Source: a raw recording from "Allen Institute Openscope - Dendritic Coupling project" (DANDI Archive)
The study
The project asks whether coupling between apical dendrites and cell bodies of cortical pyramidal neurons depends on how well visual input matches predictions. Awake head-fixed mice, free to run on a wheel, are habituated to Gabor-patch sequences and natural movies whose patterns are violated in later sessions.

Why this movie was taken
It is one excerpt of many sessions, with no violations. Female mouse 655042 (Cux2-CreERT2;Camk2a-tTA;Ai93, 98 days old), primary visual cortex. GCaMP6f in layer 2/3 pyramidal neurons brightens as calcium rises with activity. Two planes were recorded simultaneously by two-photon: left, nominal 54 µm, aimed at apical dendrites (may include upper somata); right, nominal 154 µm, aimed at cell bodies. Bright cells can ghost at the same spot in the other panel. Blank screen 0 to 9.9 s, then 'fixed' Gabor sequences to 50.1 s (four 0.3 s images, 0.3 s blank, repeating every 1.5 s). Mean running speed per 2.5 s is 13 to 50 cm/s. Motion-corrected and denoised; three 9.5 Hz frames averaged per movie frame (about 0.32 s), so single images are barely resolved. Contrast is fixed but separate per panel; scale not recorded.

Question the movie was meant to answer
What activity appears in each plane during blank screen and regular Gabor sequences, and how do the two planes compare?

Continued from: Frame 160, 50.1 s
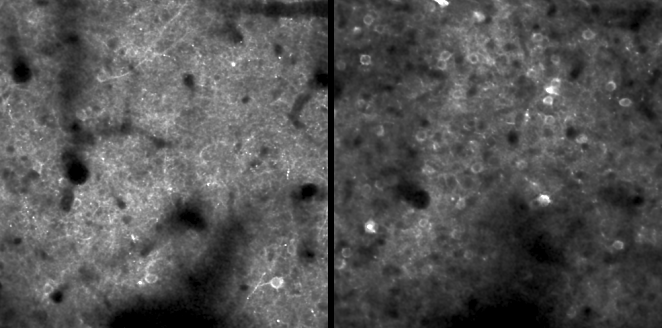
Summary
Layer 2/3 pyramidal neurons in visual cortex combine input at their basal dendrites and cell bodies with input to apical dendrites near the pia. GCaMP6f reports the calcium that enters with spikes or local dendritic events. Throughout the movie, small, changing sets of neurons fired in brief bursts while most stayed near baseline. Under the blank screen, somata and a forked dendrite flared at 1.9 s, a smaller mixed event followed at 3.8 s, and one deep neuron burst repeatedly up to the Gabor onset. From 10.4 s about ten deep cells answered the first Gabors, and the neuropil of both planes rose slightly. It then followed the 1.5 s sequence, with a trough at the start of almost every cycle. An upper soma and its probable dendrite lit together at 15.4 to 15.8 s. Broader events recruited somata and dendrites at 18.0, 22.4, 32.8 to 33.4, 47.9 and 49.5 s. Dendritic signals often vanished within about 0.3 to 1 s, while several somata stayed bright longer, consistent with faster clearance in thin processes, though continued somatic spiking could contribute.

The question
Both planes show sparse, brief activity during blank and Gabors. The deep plane shows mostly single somata bursting, some for seconds; the shallow plane shows shorter dendritic events plus a few upper somata. Gabors impose timing on the population: deep-plane onsets average about 3.8 per frame at 0.3 to 0.6 s into a sequence, against about 0.5 in the first 0.3 s and during the blank. Neuropil dips at the sequence start in 24 of 25 cycles in the deep plane and 23 of 25 in the shallow plane. Dark vessels change far less, so stray screen light is unlikely. Single cells and dendrites answer only on some cycles, so their individual image preference is unproven. The planes are coordinated as groups, since their event onsets rise together, but many somatic bursts have no visible shallow partner and no dendrite could be traced to a deep soma. Running throughout, ghosts, clipping and the short blank limit comparison. With no violations shown, the movie cannot test whether coupling depends on prediction.

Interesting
First, the same curved central dendrite lit at 18.0, 32.8 to 33.4, 41.9 and 49.5 s, always starting 0.4 to 0.6 s into a sequence, when the deep population is also most likely to fire. It may receive image-linked input gated by brain state, or follow its own soma. Confidence is moderate for image linkage, low for the source. Average its signal over hundreds of cycles, with shuffled image order and running as a covariate.

Second, an upper soma beside a vessel brightened with a long oblique dendrite at 22.4 to 22.7 s, but lagged it at 24.0 to 24.3 s and flared without it at 25.2 s. They may share input rather than belong to one cell, although back-propagation can fail; in layer 5 cells of V1, many somatic events do not reach the tuft (PMC6974354). Confidence is low for one cell. Trace the cell in a structural stack, then image both compartments faster.

Third, the dendrites active from 32.8 s followed different courses, and a somatic rebound at 34.4 to 34.7 s had no matching dendritic cluster. Recruitment may be local or vary between bursts. Confidence is low, since focus and sampling could mislead. Test with sparse labelling and fast volumetric imaging.

